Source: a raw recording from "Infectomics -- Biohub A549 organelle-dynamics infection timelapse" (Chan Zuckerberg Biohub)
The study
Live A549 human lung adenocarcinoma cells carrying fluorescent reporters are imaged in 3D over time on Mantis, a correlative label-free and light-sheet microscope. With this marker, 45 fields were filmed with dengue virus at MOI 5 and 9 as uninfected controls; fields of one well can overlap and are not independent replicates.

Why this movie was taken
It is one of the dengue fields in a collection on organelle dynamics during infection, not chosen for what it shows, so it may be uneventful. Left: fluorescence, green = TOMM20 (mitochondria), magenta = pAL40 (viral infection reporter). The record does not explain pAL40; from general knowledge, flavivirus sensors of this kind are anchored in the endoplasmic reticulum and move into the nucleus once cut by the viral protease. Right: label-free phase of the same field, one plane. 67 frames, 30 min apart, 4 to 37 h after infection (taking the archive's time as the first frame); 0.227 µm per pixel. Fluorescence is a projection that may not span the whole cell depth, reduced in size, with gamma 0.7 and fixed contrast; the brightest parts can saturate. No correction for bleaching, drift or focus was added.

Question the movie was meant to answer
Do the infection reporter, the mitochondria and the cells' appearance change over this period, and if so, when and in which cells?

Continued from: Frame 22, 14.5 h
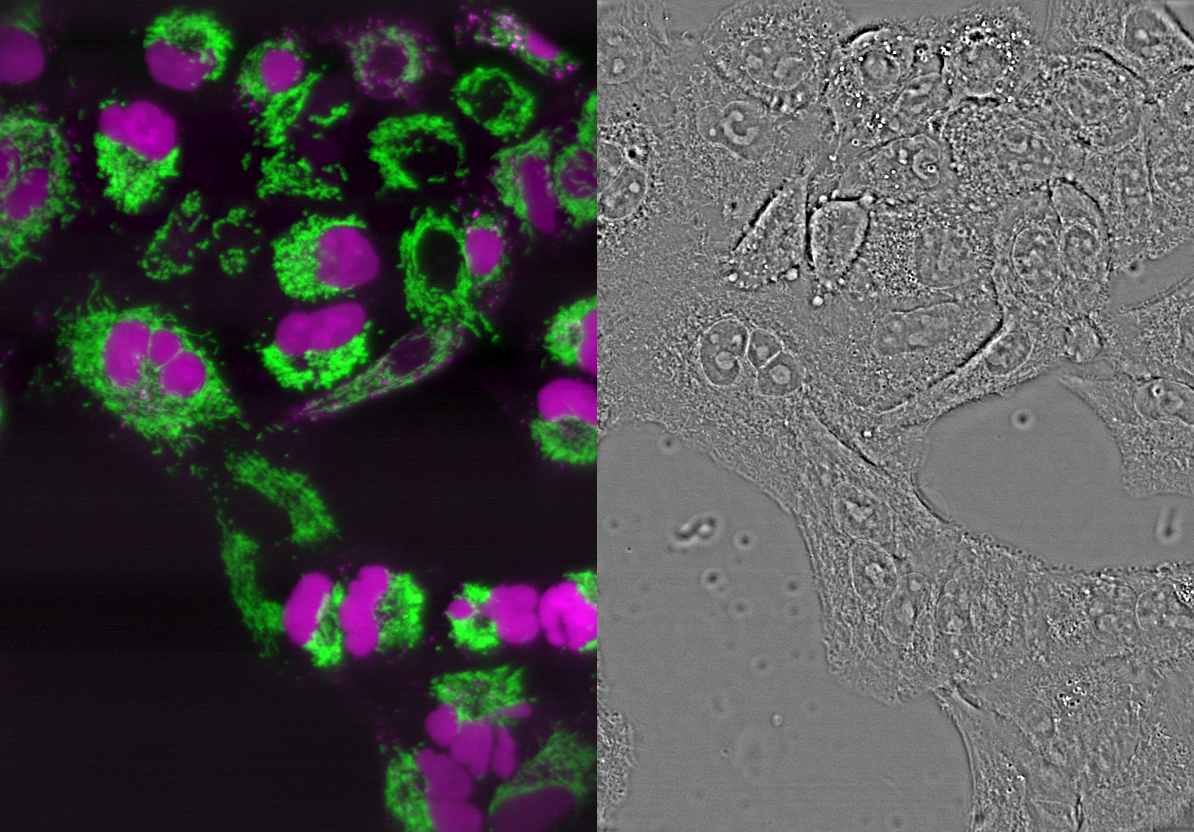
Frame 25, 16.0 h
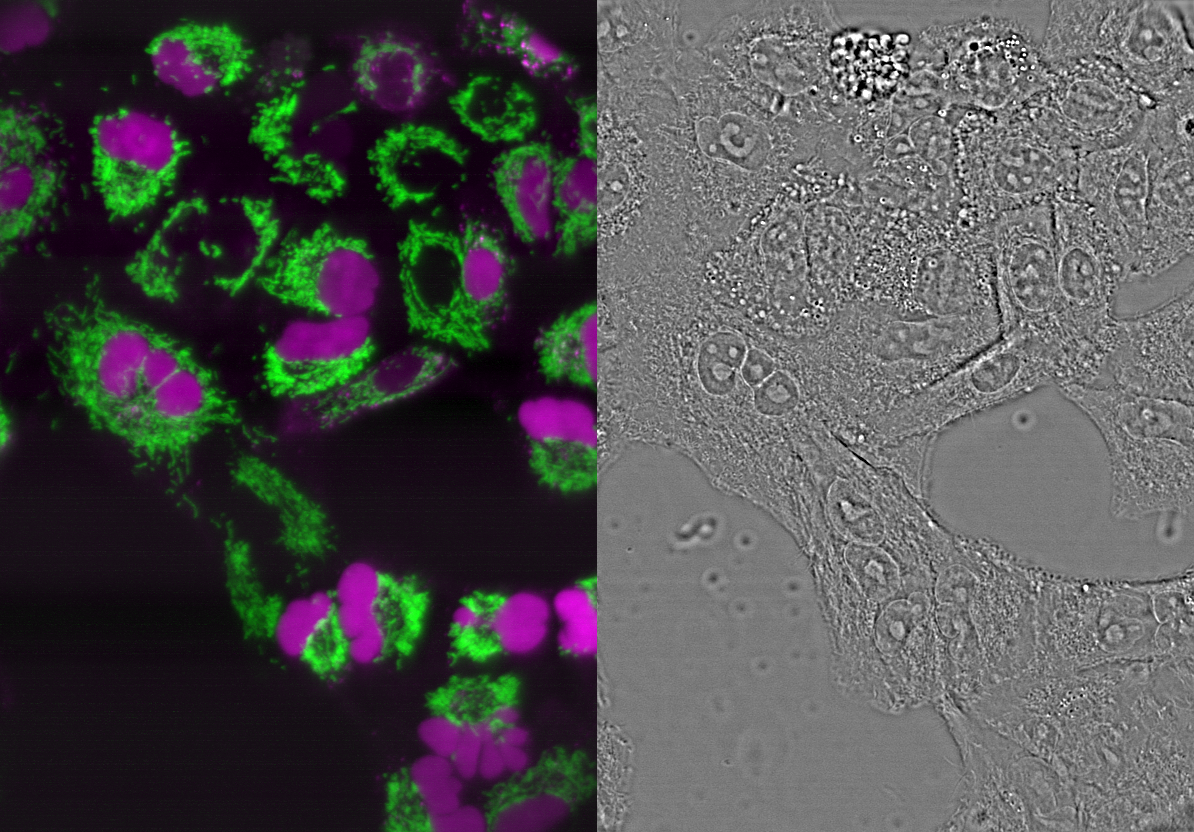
The first clear cell death in this movie takes place in a reporter-carrying cell at the island's upper margin. At 14.5 h it is still attached, with a compact pAL40-filled nucleus and intact TOMM20, though already rimmed by dense granules. By 15.0 h it has shrunk and is blebbing, its nuclear signal reduced to a small remnant. By 15.5 h it is a cluster of blebs with almost no pAL40 or TOMM20, and it stays so at 16.0 h. Mitotic rounding here left smooth spheres that divided, so this is probably apoptosis, with leakage or breakdown of the proteins; lifting out of the projected depth could also dim them. Dengue may have triggered it, but one death cannot establish that.

The pair born by 14.5 h flattens, and its TOMM20 dots join into tubules on the outer sides of still-dark nuclei. The trinucleate and small edge cells hold steady nuclear pAL40 and healthy mitochondria, so nuclear reporter alone does not predict imminent death.

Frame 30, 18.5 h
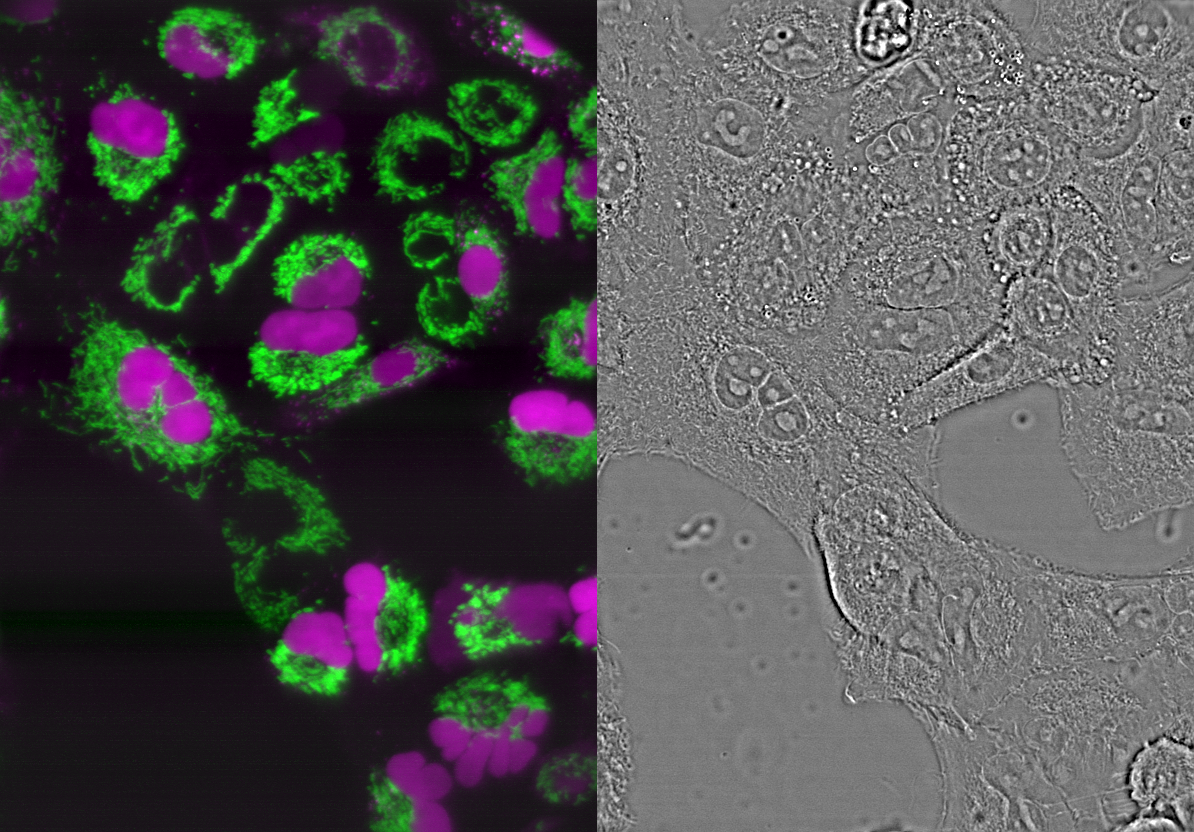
Nuclear release of pAL40 now reaches the elongated edge cell, whose nucleus had stayed dim. Its nucleus is flat at baseline through 17.0 h and then triples within an hour and a half, while the cell stays flat with tubular TOMM20. It did not divide in this interval, and so sharp an onset after many quiet hours fits NS2B-NS3 cleavage better than slow build-up of leaky reporter. This cell can therefore no longer serve as a stable dim comparison.

The reporter-poor cell beside the small edge cell rounds at 17.5 h, divides by 18.0 h and re-forms TOMM20 rings around dark nuclei by 18.5 h. A reporter-bearing cell at the bottom also rounds by 18.0 h, losing its nuclear signal as its TOMM20 thins. Mitosis is likely, but daughters are not yet visible.

In the lower group's right-hand neighbour, nuclear pAL40 abruptly dims by 18.5 h and hazes the whole flat cytoplasm without rounding, perhaps from nuclear-envelope rupture; early mitosis is an alternative. The dead cell's small blebs merge into larger vesicles, consistent with post-apoptotic swelling.

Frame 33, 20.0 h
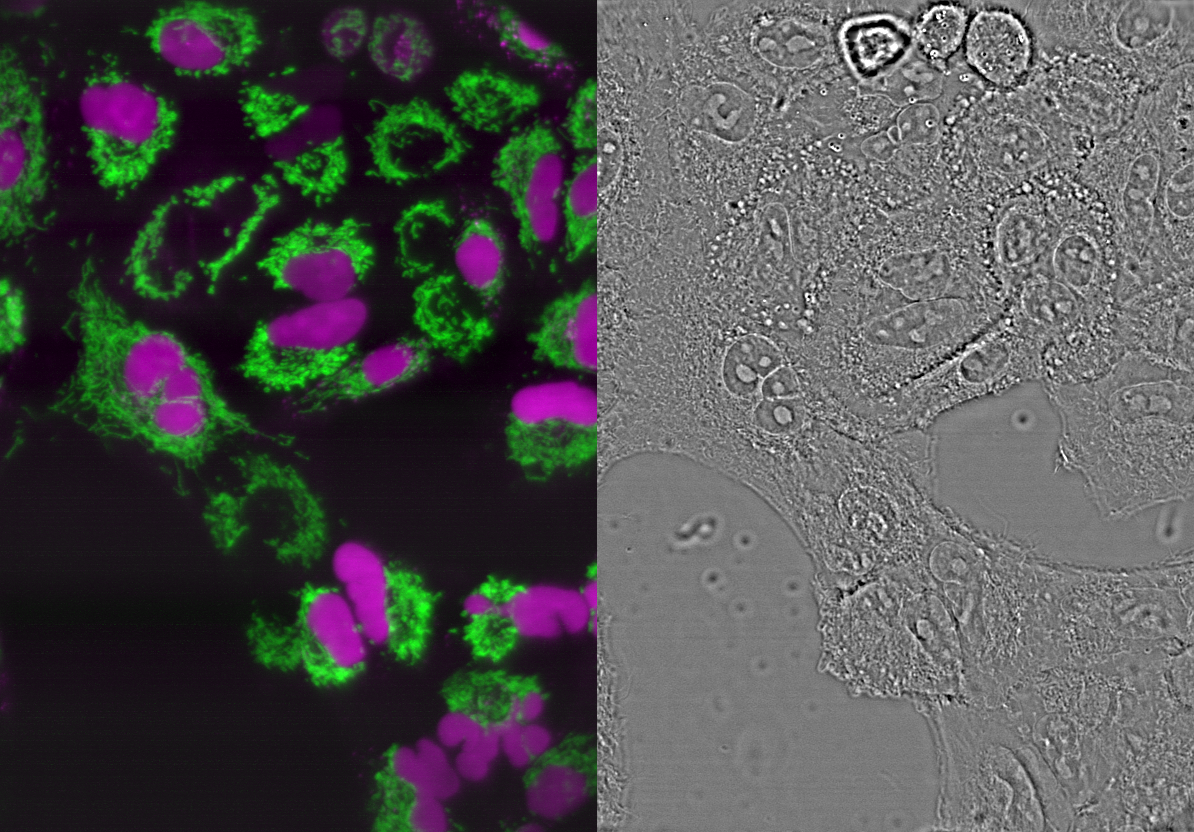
The lower group's right-hand neighbour recovers its nuclear compartment, which supports transient nuclear-envelope rupture and makes early mitosis unlikely. Its pAL40, hazing the cytoplasm at 18.5 h, is back in one flat nucleus by 19.0 h and stays there. The small reporter-filled body beside it is a nuclear lobe joined by a thin neck, already present at 17.0 h, so it preceded the leak; such a strongly curved neck is a plausible weak point. In other cells ESCRT-III reseals such breaks; the fast return fits re-import of existing reporter and says nothing about new viral cleavage.

Cycling continues. The dim, reporter-hazed cell beside the dead one rounds by 19.5 h and is two smooth spheres by 20.0 h, with patchy pAL40 and little TOMM20. The bottom cell that rounded is flat by 19.0 h with its nucleus refilled, so it probably completed mitosis, though no sister is visible.

Without dividing, the elongated edge cell gains about a third more nuclear pAL40, consistent with continuing cleavage or accumulation. The trinucleate cell keeps long TOMM20 tubules around reporter-filled nuclei, so its nuclear signal still comes without mitochondrial fragmentation.

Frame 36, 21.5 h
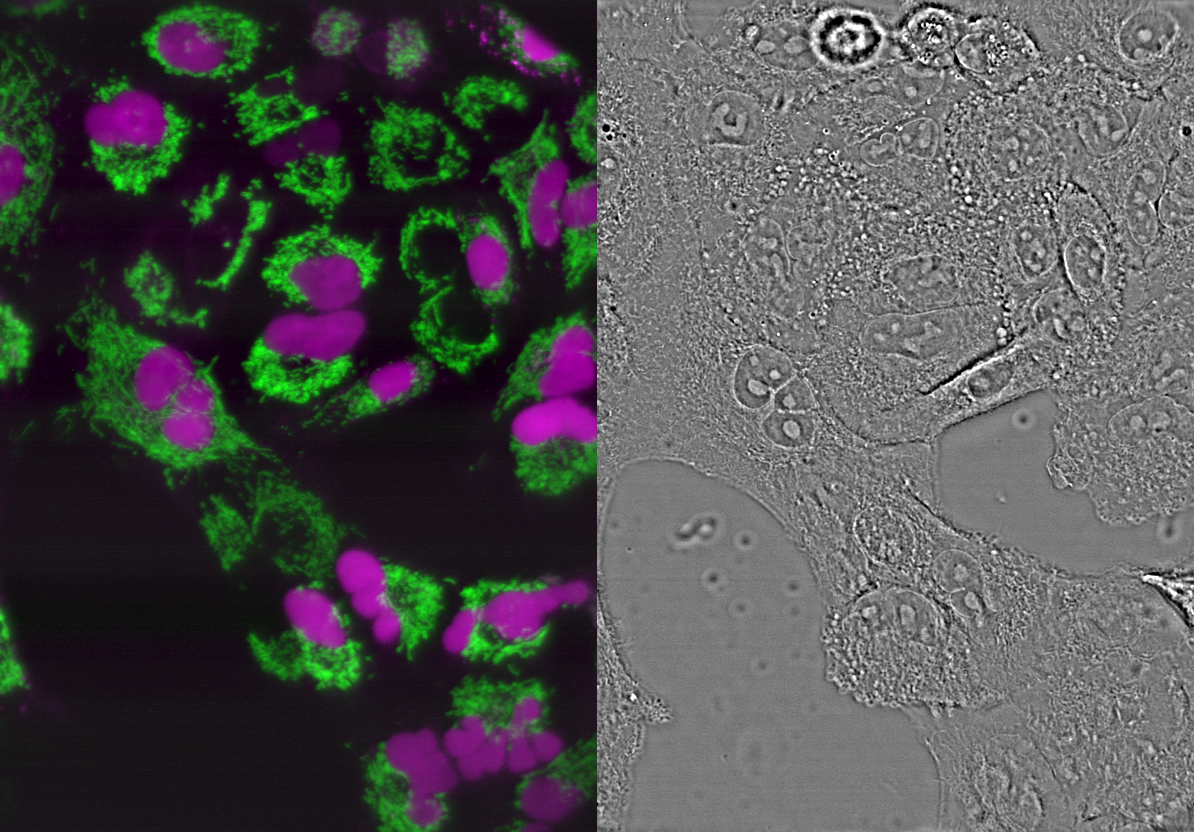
A reporter-bright A549 cell at the right edge, sister of the lower group's right-hand neighbour, probably dies as other cells reshape their nuclei. Its intense nuclear pAL40 is still present at 20.0 h; by 20.5 h it is gone, with a dense cluster of blebs and only weak TOMM20 in its place. As in the earlier death, apoptosis is inferred and dengue cannot be singled out as the cause.

In the lower group, the right-hand sister's elongated nucleus pinches between 20.5 and 21.5 h into connected lobes with a small terminal bud. Its right-hand neighbour's small nuclear lobe enlarges as the nucleus stretches away from it. Both stay flat with dense TOMM20 networks, which argues against mitosis or apoptotic fragmentation. Cytoskeletal force or a weak lamina could deform them; nothing here ties this to dengue.

The two spheres beside the earlier dead cell re-spread unusually slowly. By 21.5 h one is flattening, with recovering TOMM20 and a faint pAL40 compartment that is probably its nucleus, while the other remains round and granular; late mitotic exit or stress could explain this.

The reporter-poor cells at the island's upper left gather one TOMM20 arc into a compact patch. Nuclear pAL40 in the edge cells holds nearly steady, while the trinucleate nuclei dim somewhat.

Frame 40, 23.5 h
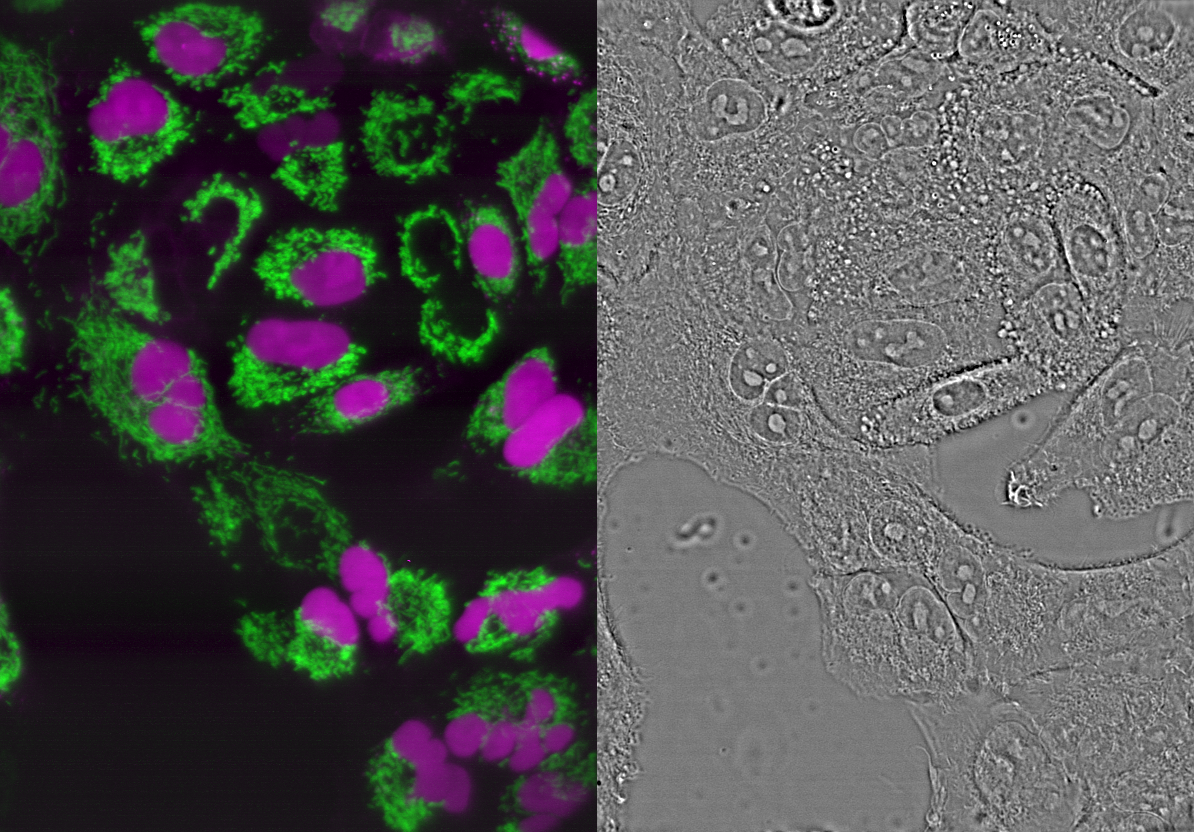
The A549 cells are now mainly migrating and reshaping, with no clear new division or death, while reporter release continues quietly in a few. Across the gap, the right-edge cells advance into open substrate: their broad front narrows by 23.0 h into a point with a ruffling tip, while two pAL40-filled nuclei swing nearly parallel. Polarised actin protrusion, with the cytoskeleton pulling or pushing the nuclei, would explain this coupling.

The elongated edge cell changes from a steep, narrow ridge to a wider, flatter body, and its nucleus both widens and brightens by roughly a sixth, so its reporter pool is still growing. The once reporter-poor upper pair, born near 13.5 h, now shows clearly visible nuclear pAL40, more than twice its 16 h level and long after post-mitotic refilling should have ended; slow cleavage or import of a small pool would fit.

The lobed nuclei of the lower group persist with dense TOMM20 networks, again arguing against apoptotic fragmentation. In the upper-left reporter-poor cells, separate TOMM20 patches join into a continuous arc, probably by perinuclear gathering; fusion itself is not resolved.

Granules become more conspicuous around the small edge cell's cluster. Similar granules rimmed the cell that died, but here TOMM20 stays intact, so lipid droplets, vesicles or early stress all remain possible.

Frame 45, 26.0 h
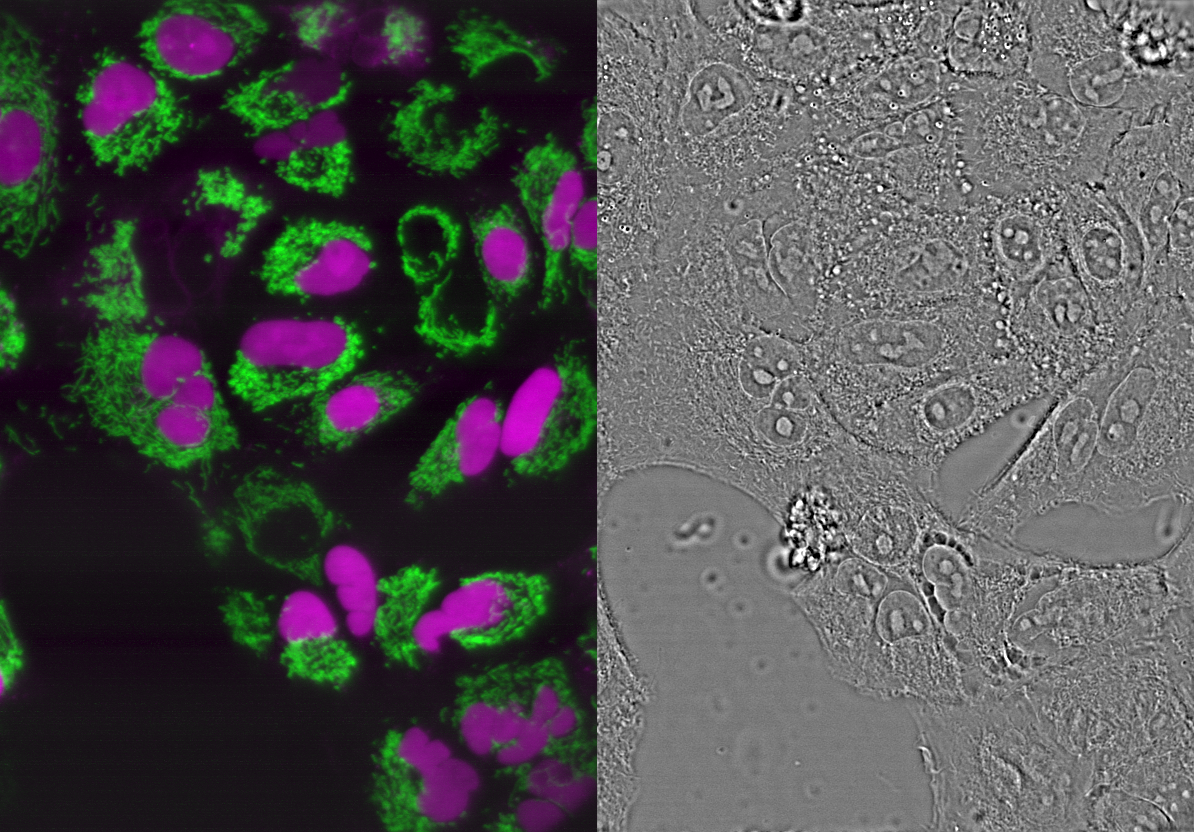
A pAL40-bright cell at the island's upper-right corner probably dies late in this interval. Its compact nuclear signal persists through 25.5 h, with dark-rimmed vacuoles near its nucleus from about 24.5 h; by 26.0 h the signal is gone and a dense, blebbed cluster lies in its place. The abrupt loss resembles the earlier deaths, but apoptosis is inferred, and a death in a reporter-positive cell cannot be pinned on dengue. The adjoining TOMM20-positive cell extends a tubular arc toward the site, perhaps spreading into the freed space.

Vacuoles also appear in a living cell: the lower group's right-hand sister, with the lobed, reporter-filled nucleus, gains a rim of them around that nucleus from 25.5 h, clear by 26.0 h, while its TOMM20 stays networked.

A granular cluster appears fully formed beside the lower group at 25.5 h, without a visible shrinking precursor and with no obvious reporter. It is probably a dead cell that drifted in, although local death is possible because part of the weak TOMM20 network there fades; overlying debris could also dim it.

Across the gap, the right-edge cells extend until they meet the lower group by 25.5–26.0 h, dividing the bare space, while their two nuclei separate. The trinucleate and elongated edge cells keep their nuclear pAL40 and intact mitochondria.

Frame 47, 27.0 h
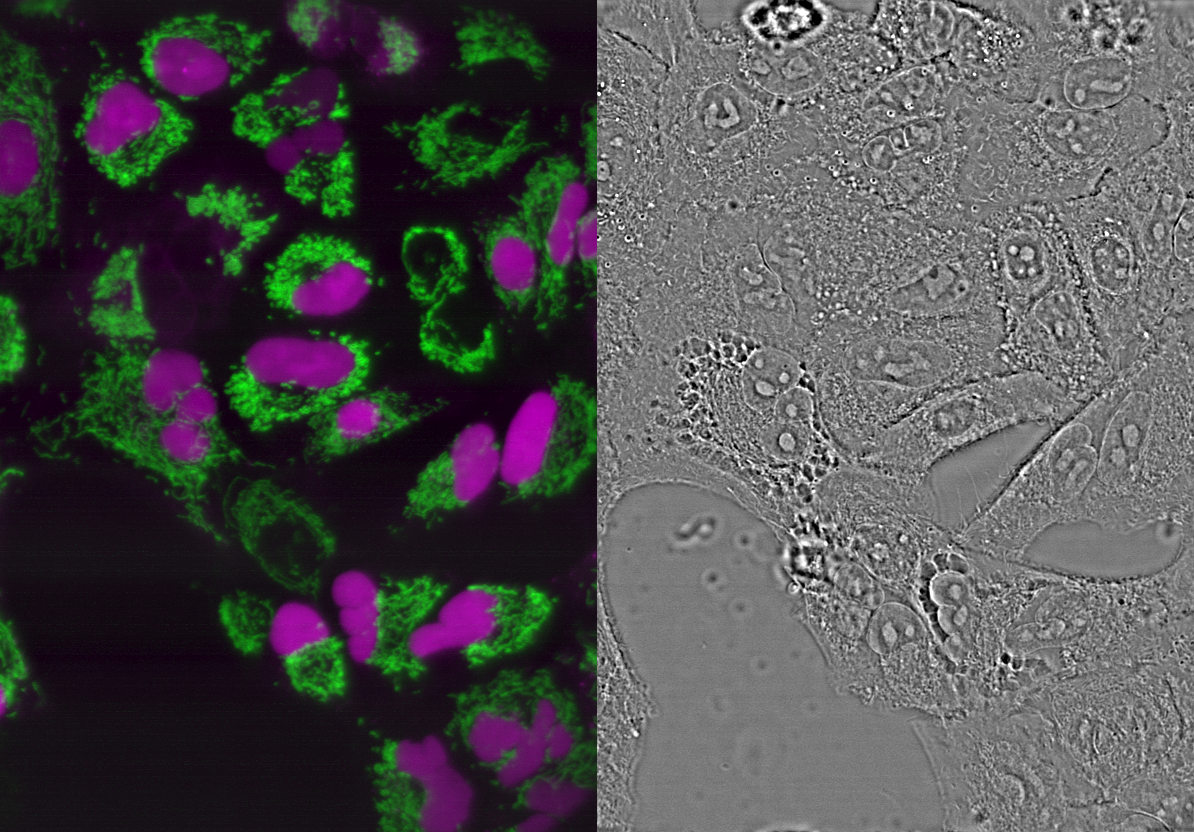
The trinucleate cell, one of the best candidates for infection, becomes strongly vacuolated, its first overt sign of stress. At 26.0 h its cytoplasm is smooth; small vacuoles gather on its outer side by 26.5 h, and by 27.0 h larger ones form a foamy rim around much of the cell. Its nuclei keep their pAL40 and nucleoli, and TOMM20 remains tubular though looser, so neither nuclear leakage nor wholesale mitochondrial fragmentation accompanies this. Swollen endosomes, macropinosomes or dilated ER could form the rim; some compartments may be gaps between tethers if the edge is retracting. Zika, a related flavivirus, vacuolates other human cells with ER changes [PMC7508361], but uptake of material from the nearby dead cell or general stress is also possible. The change comes hours after reporter release, with no new nuclear rise.

The lower group's right-hand sister vacuolates in parallel: its rim of vacuoles lengthens along the lobed, reporter-filled nucleus, and smaller ones collect near its right-hand neighbour. The dead cluster beside the lower group shrinks, and that at the upper-right corner becomes less compact, through engulfment, dispersal or drift from focus. Other reporter-filled cells stay flat without comparable vacuolation.

